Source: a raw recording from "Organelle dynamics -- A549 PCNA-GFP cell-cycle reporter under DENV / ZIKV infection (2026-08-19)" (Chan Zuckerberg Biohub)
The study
Live A549 human lung adenocarcinoma cells, with PCNA endogenously tagged with GFP, were left uninfected or infected with Dengue or Zika virus at MOI 5 (70,000 cells seeded per well) and imaged in 3D on a correlative label-free and light-sheet microscope. The archive pairs label-free and fluorescence images to follow organelles and the cell cycle during infection.

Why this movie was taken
It is one of 25 fields of the uninfected control well, B2; no virus was added. Left panel: PCNA-GFP in white, a reporter of DNA replication foci in S phase. Right panel: label-free phase of the same field, one plane. 67 frames, 30 min apart, from 5 h to 38 h after the other wells were infected; 0.227 µm per pixel. Fluorescence is a projection that may not span the cells' whole depth, shown at gamma 0.55 with fixed contrast; the brightest parts can saturate. Bleaching, drift and focus are uncorrected. Fields of one well can overlap, so they are not independent replicates. The field was not chosen for what it shows and may be uneventful.

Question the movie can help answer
How do PCNA signal, cell shape and cell number behave over time without virus, as a baseline for the infected wells?

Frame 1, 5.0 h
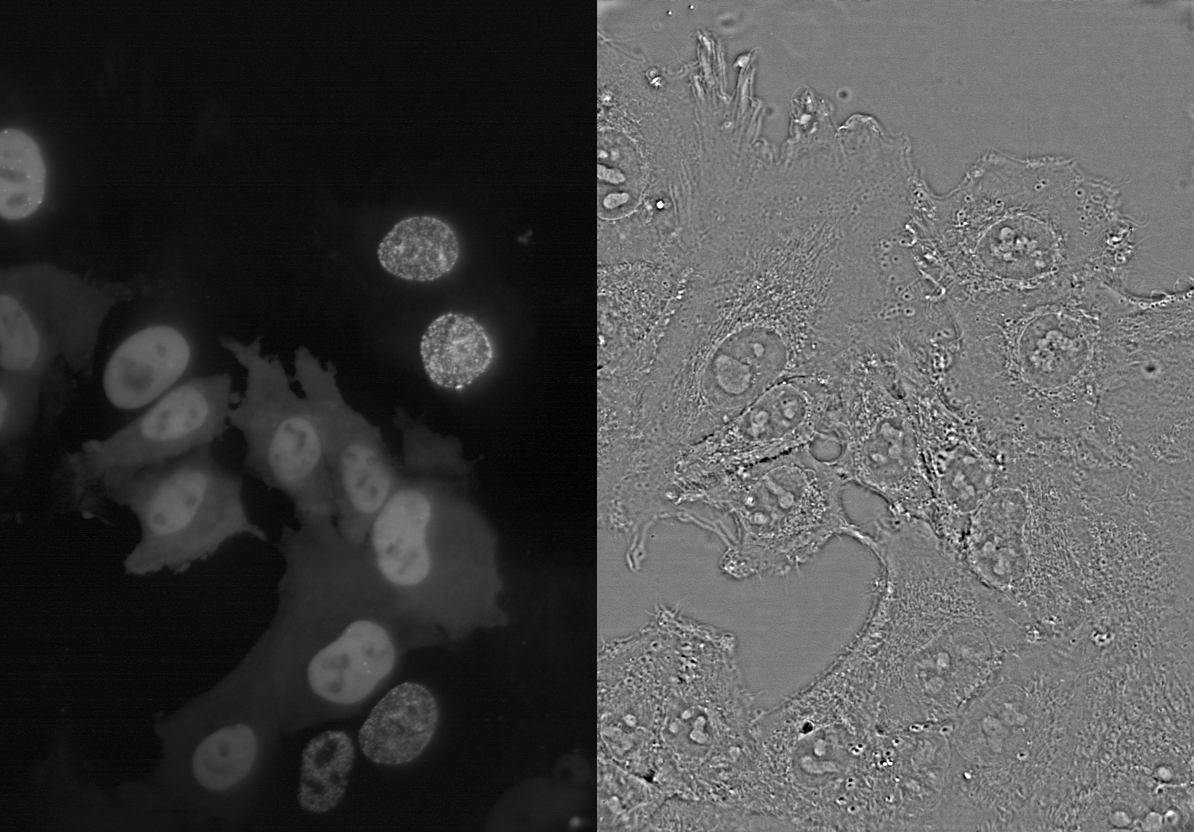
These A549 cells form an unsynchronised epithelial patch, and PCNA-GFP shows where each one stands in its cycle. PCNA is the trimeric clamp that encircles DNA and holds polymerases at the replication fork. While forks are active it gathers into foci; outside S phase it is mostly unbound and spreads through the nucleoplasm, largely excluded from nucleoli. In other work, foci go from many and fine in early S to fewer and larger in late S, and then disappear before mitosis. With no virus added, this well should show how often cells replicate, divide, move and die on their own.

Four nuclei are clearly in S phase, packed with foci: two near the free edge and two at the opposite end of the patch. A nucleus cut by the field border has only a few scattered puncta, mostly near its rim, so it is probably finishing S. Most others hold diffuse PCNA with dark nucleoli, consistent with G1 or G2, which one frame cannot separate. Several smaller central cells also carry PCNA in the cytoplasm, possibly a G1 trait, although expression may simply vary. The cells are flat, with broad lamellae bordering cell-free gaps, and none is visibly rounded for mitosis.

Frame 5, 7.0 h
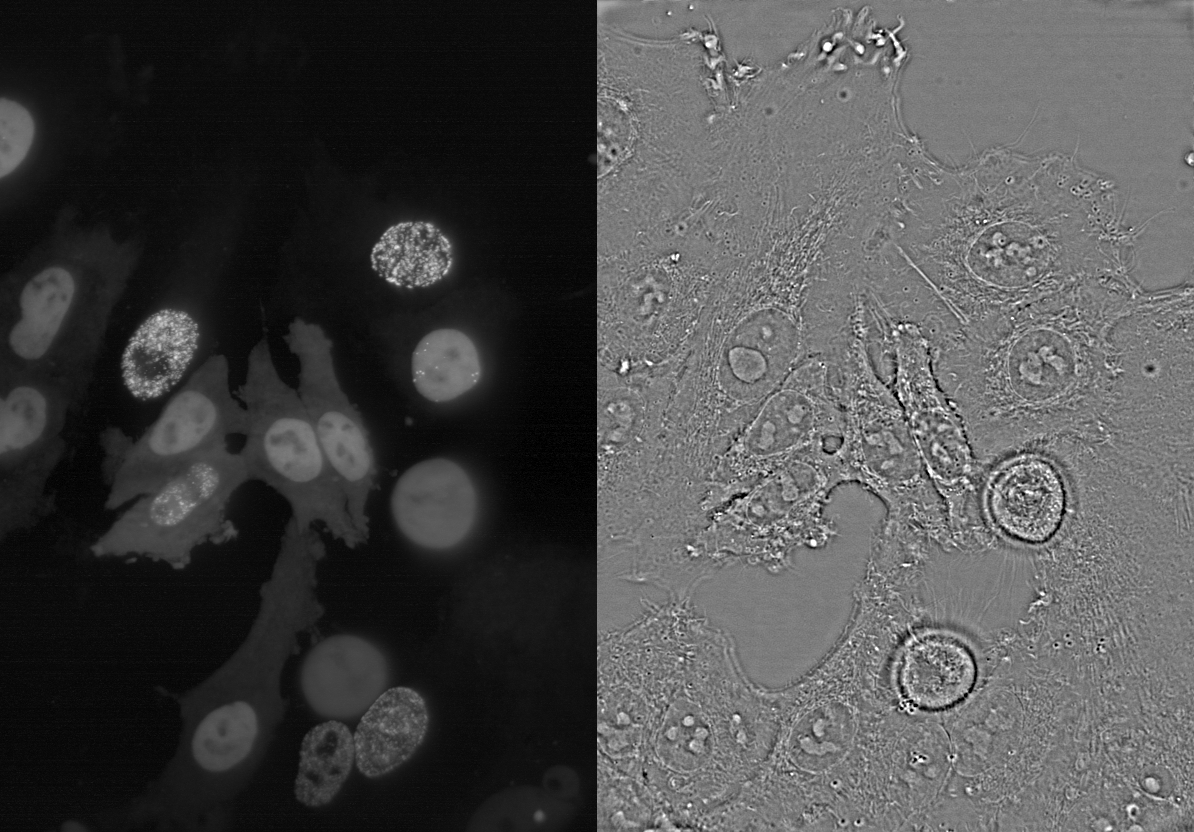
Several cells crossed cell-cycle boundaries within two hours. Two adjacent cells entered mitosis between 6.5 and 7.0 h: both rounded up, and PCNA now fills each cell evenly without a nuclear outline, as expected once the envelope breaks down. They were therefore in G2 beforehand. Their retreat opened a gap crossed by fine retraction fibres, which probably keep the rounded cells anchored. A third cell, at the lower border, had already contracted and brightened evenly by 6.5 h, so it is probably mitotic too, mostly outside the field. No daughters are visible yet.

One free-edge nucleus completed most of S phase: its foci coarsened until 6.0 h, then mostly dispersed within 30 min, leaving a few puncta at the rim, probably the last heterochromatin replicating. Its neighbour's foci are now coarsening. The border nucleus has lost its puncta, supporting its exit from S.

Two diffuse nuclei instead began replicating, one by 6.0 h and a smaller one by 6.5–7.0 h, so both were in G1. The smaller had cytoplasmic PCNA, but so did one of the now mitotic cells, which weakens the idea that it marks G1.

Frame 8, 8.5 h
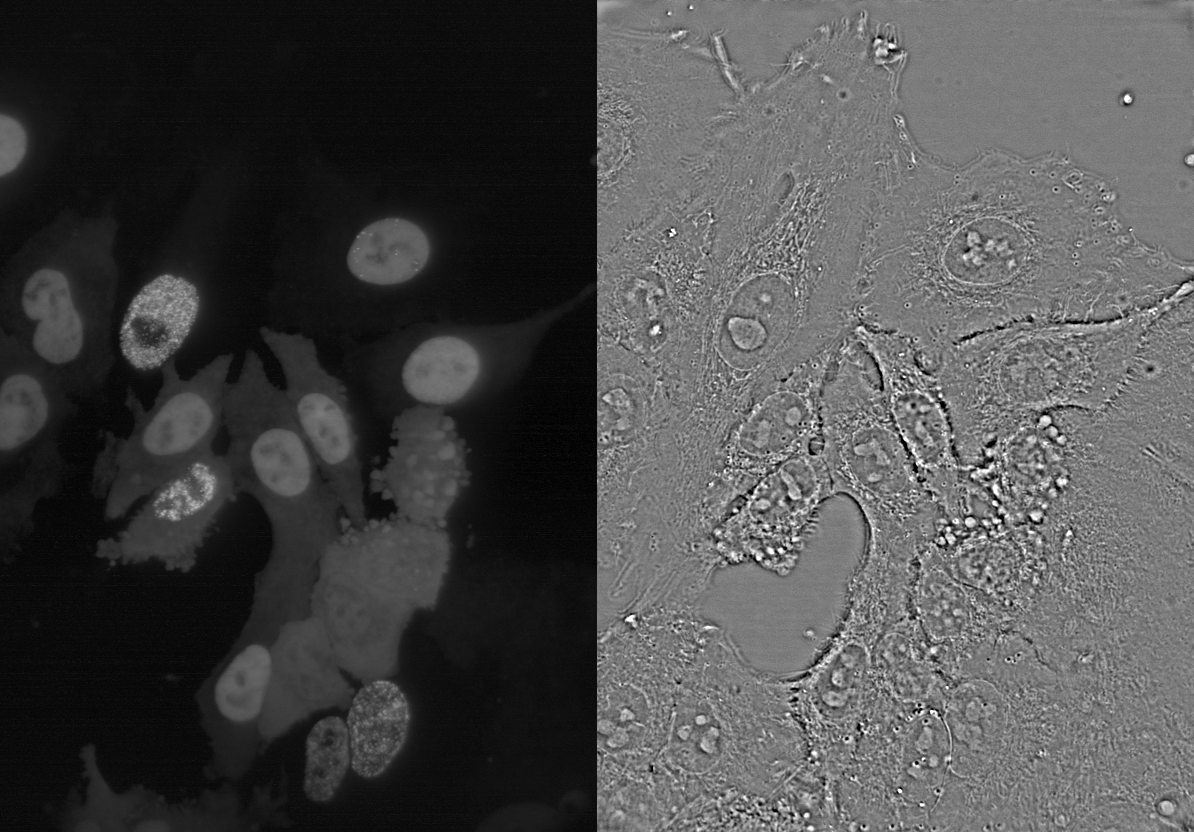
Both fully visible mitotic cells divided between 7.0 and 7.5 h, adding two cells, and their four daughters are now re-entering interphase. The lower pair was already spreading at 7.5 h, while the upper pair was still round, so the lower cell probably divided slightly earlier. The daughters have since refilled the gap left by rounding. The upper pair still blebs, as cortical tension and adhesion presumably rebalance. The cell at the lower border divided too: by 8.0 h one smooth and one heavily blebbing daughter were spreading into view. Phase shows nucleoli in re-formed nuclei of the lower of the central pairs, yet PCNA remains almost even across nucleus and cytoplasm. Its nuclear recovery is therefore slow in these cells, which revives the idea that cytoplasmic PCNA marks recently divided cells, though not exclusively.

The second free-edge nucleus repeated its neighbour's S-phase exit: foci became fewer and brighter by 8.0 h, then largely dispersed by 8.5 h as late forks finished and unloaded PCNA. The neighbour lost its last puncta by 8.0 h and is now presumably in G2. The small replicating nucleus gained brighter, coarser foci; the other three S-phase nuclei are still replicating.

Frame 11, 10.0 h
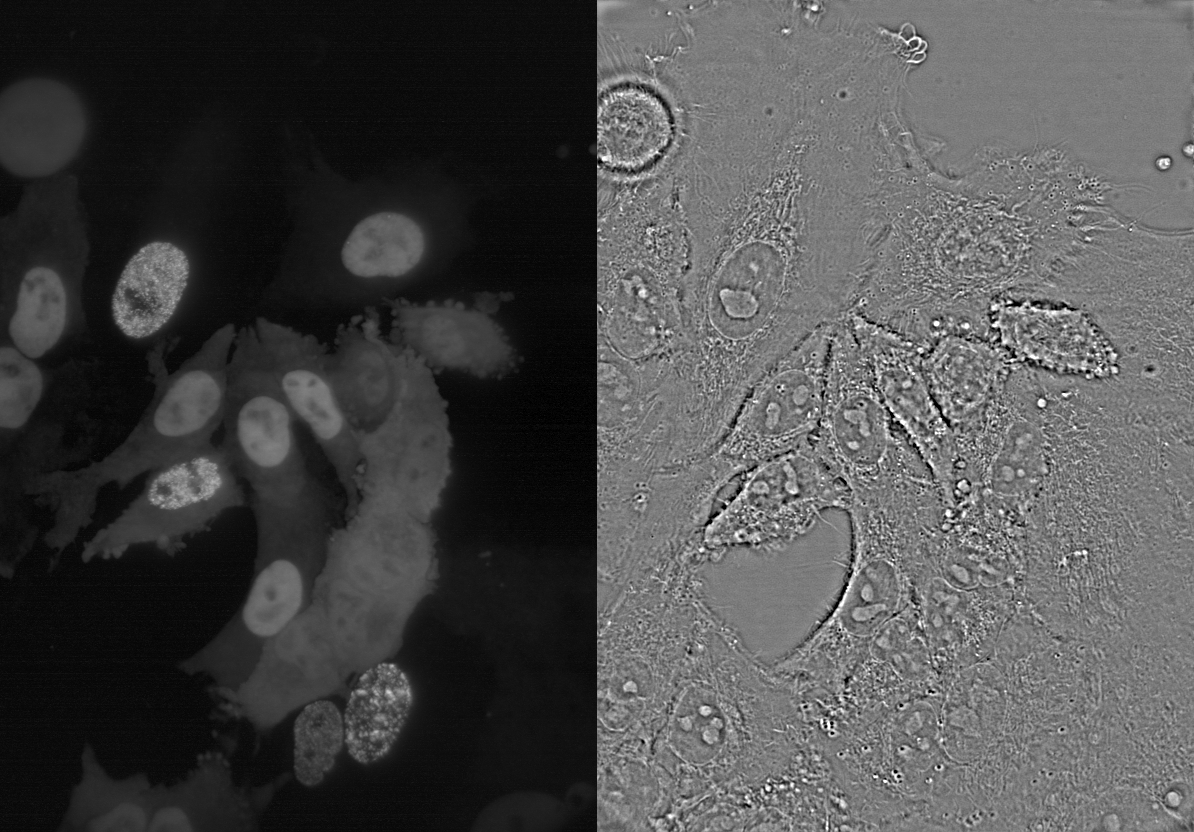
Two more cells entered mitosis, and one has already divided, adding a cell. It is the free-edge neighbour that left S phase by 6.5 h: flat at 8.5 h, round with retraction fibres at 9.0 h, and two blebbing daughters at 9.5 h. Its G2 thus lasted about 2–3 h, and rounding through cleavage took under an hour. One daughter has since flattened, with a nuclear outline visible; its sister remains compact. The border cell rounded by 9.5 h and has not divided. Having lost its puncta by 7.0 h, it probably spent roughly 2–3 h in G2.

The four earlier central daughters have flattened and largely stopped blebbing, yet PCNA remains nearly even across nucleus and cytoplasm at least 2.5 h after division. The lower-border daughters differ: both nuclei already stand out from the cytoplasm at 9.5–10.0 h, so slow nuclear recovery is not general.

The free-edge nucleus lost its last rim puncta by 9.5 h, and at 10.0 h its nucleoli have dissolved into granular chromatin, so it is probably in prophase. One nucleus of the lower S-phase pair now has coarser, brighter foci, suggesting later S. The small replicating nucleus has enlarged and its foci look finer and more evenly spread, so its earlier coarsening may have reflected compaction rather than S-phase progress.

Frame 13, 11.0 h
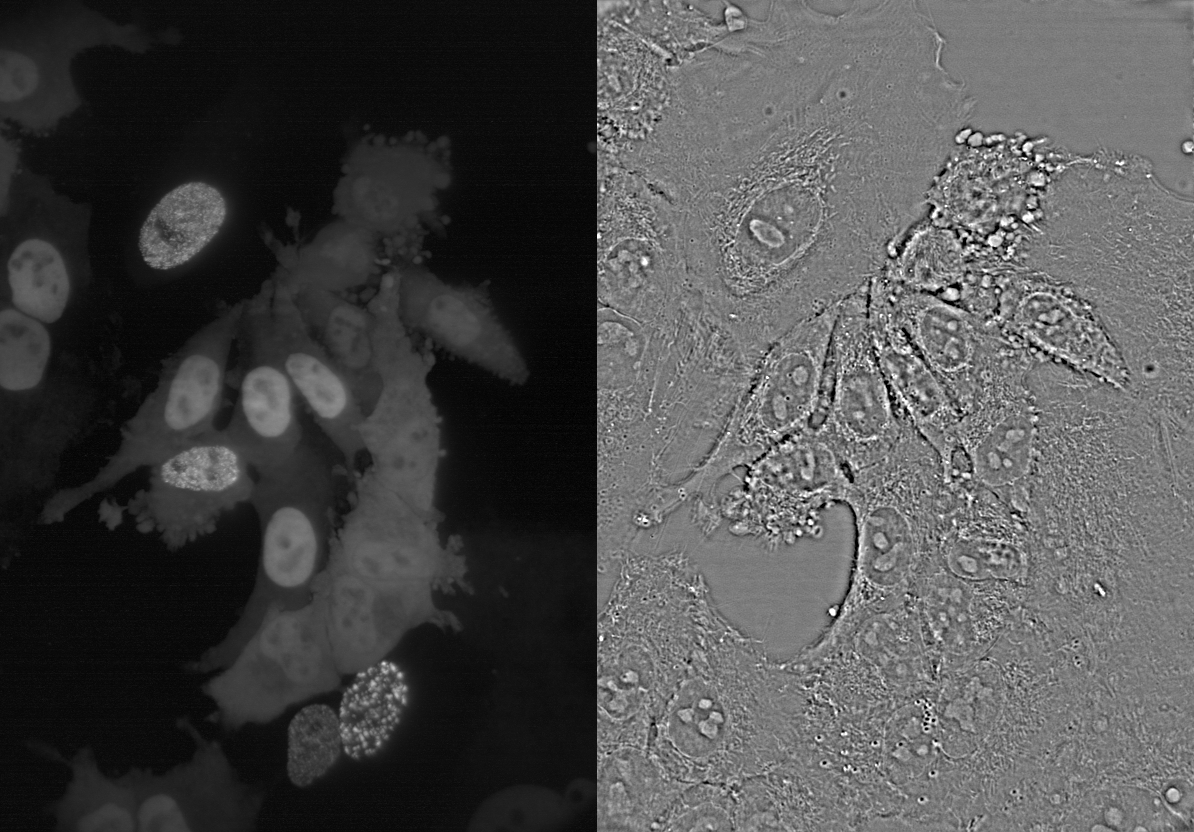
The free-edge cell has divided, adding a cell. It was flat at 10.0 h, round with retraction fibres and evenly distributed PCNA at 10.5 h, and two unequally spread daughters at 11.0 h, the outer one blebbing heavily. Since its last puncta vanished between 8.5 and 9.5 h and it rounded after 10.0 h, its G2 lasted roughly 0.5–2 h. The border cell probably divided by 10.5 h. One daughter is respreading with a faint PCNA-enriched nucleus, while the presumed sister is cut by the field border.

About 3.5–4 h after division, the first daughters' nuclei and dark nucleoli are easier to see, suggesting that nuclear PCNA is beginning to rise relative to cytoplasm.

In the lower S-phase pair, the larger nucleus now has fewer, bigger foci, fitting late replication of clustered heterochromatin; its neighbour keeps dim, fine foci. The small replicating cell withdrew its pointed tail after 10.5 h and pushed a ruffled, blebbing edge into the gap, so replication does not prevent rapid cortical remodelling.

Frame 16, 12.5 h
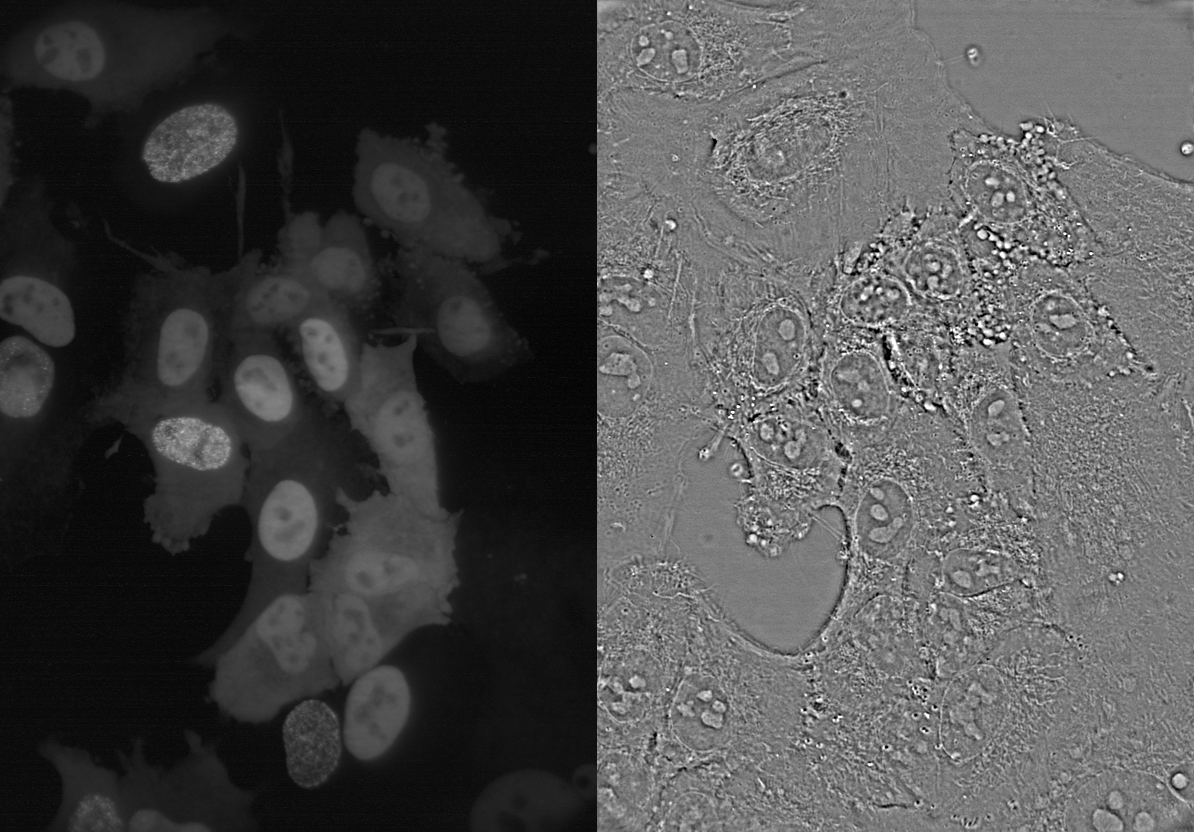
Nuclear PCNA is rising in the daughter cells as they settle into interphase, and it does so at different rates. The heavily blebbing free-edge daughter has flattened, and by 12.0 h, no more than 1.5 h after division, its nucleus stands out from the cytoplasm with dark nucleoli. The border daughter shows the same after at least 2 h, while the four central daughters reach a modest contrast only about 5 h after division. Their brighter cytoplasm may mean they simply hold more PCNA.

The larger nucleus of the lower S-phase pair still had fewer, fading foci at 11.5 h and was diffuse by 12.0 h: its last forks finished and the clamps unloaded. Its neighbour keeps fine foci. Two previously diffuse nuclei now carry puncta and were therefore in G1, one at the side border and one at the lower border. The lower one is a daughter born there by 8.0 h and already granular at 12.0 h, so its G1 lasted only about 4–5 h; its sister is still diffuse. No cell entered mitosis.

Central cells withdrew their pointed tails and broadened, leaving thin trailing fibres, probably at adhesions slow to release.

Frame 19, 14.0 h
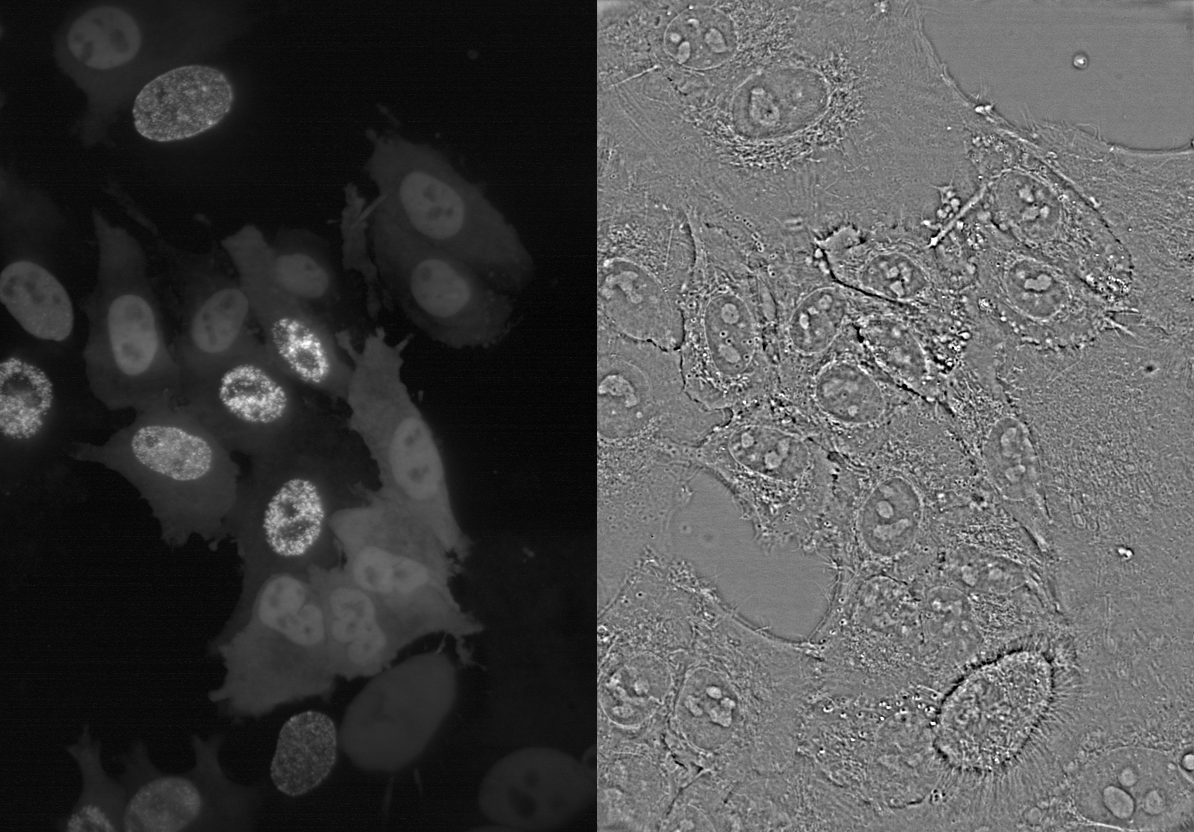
Several neighbouring cells crossed from G1 into S phase, and the switch was fast. The side-border nucleus went from sparse puncta to packed foci by 13.0 h. Two central nuclei, nearly diffuse with only hints of foci at 13.0 h, were full of bright foci by 13.5 h, and a third followed by 14.0 h. They were therefore in G1, not G2. PCNA between their foci darkens, as expected when soluble clamps are loaded at many origins firing within a short window. Such close timing could reflect shared ancestry, but their births were not seen. Shared birth does not ensure it: at the lower border the second daughter shows its first faint puncta only at 14.0 h, about 2 h after its sister.

The cell that left S phase by 12.0 h is now in mitosis. It was still flat with nuclear PCNA at 13.5 h, but by 14.0 h it has contracted amid retraction fibres, and PCNA fills it evenly and dimly, so envelope breakdown has probably released the nuclear pool. Its G2 lasted about 1.5–2.5 h, in line with the earlier cells. Its replicating neighbour still holds fine foci.

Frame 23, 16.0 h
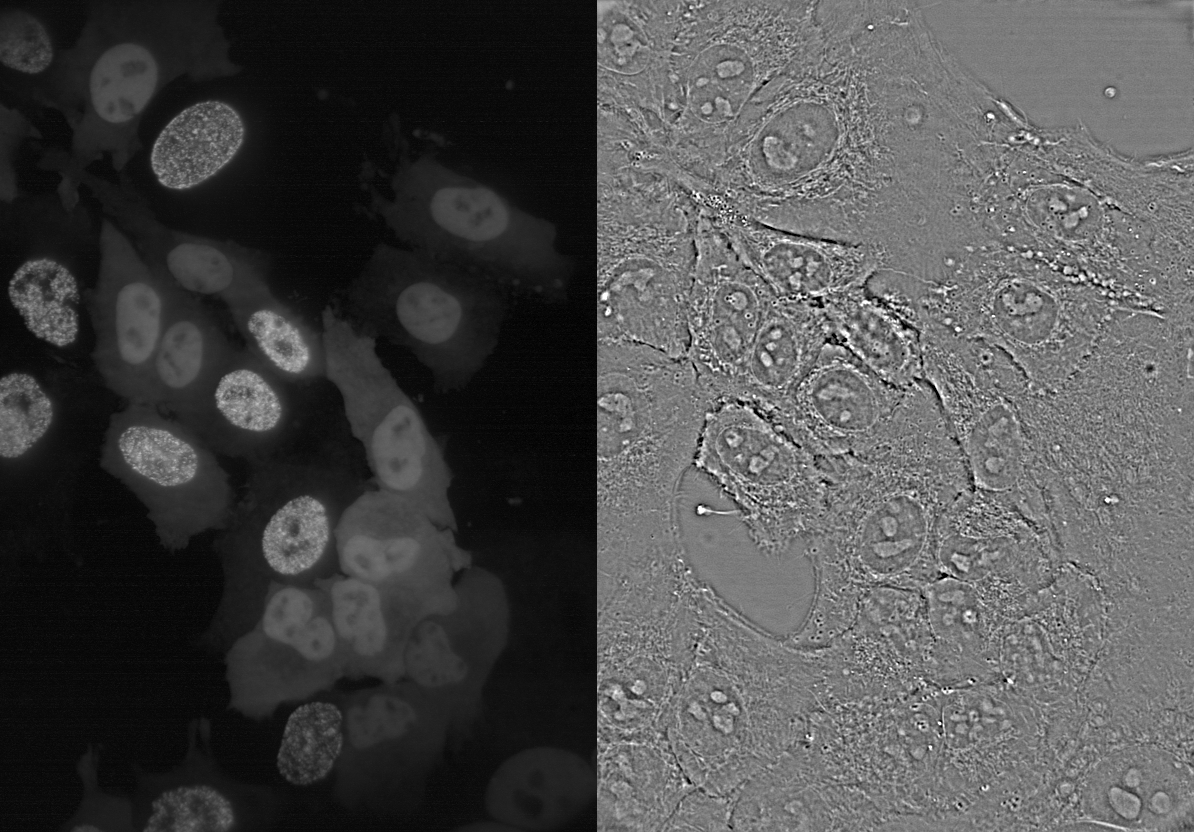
The cell in mitosis divided by 14.5 h, adding a cell, while more of its neighbours began or continued replicating. Its two daughters were blebbing at 14.5 h and flat by 15.0 h. At 16.0 h their PCNA-dim nuclei barely exceed the cytoplasm, so nuclear recovery is again slow.

The upper side-border nucleus went from nearly diffuse to packed with foci by 14.5 h, so it had been in G1. The later of the two lower-border sisters has also progressed, from dim puncta to densely packed foci, putting its G1 near 6–7 h. The three central nuclei began S with bright, clumped foci that became finer and more even by 15.5–16.0 h, probably as more origins fire across euchromatin. The small replicating nucleus did this earlier, so its coarsening was probably a normal early-S pattern, not the compaction I suggested. The long-replicating nucleus of the lower pair now has coarser foci, consistent with later S after at least 11 h.

Replicating and non-replicating cells keep moving: two neighbours near the free edge separated, leaving beaded remnants between them.

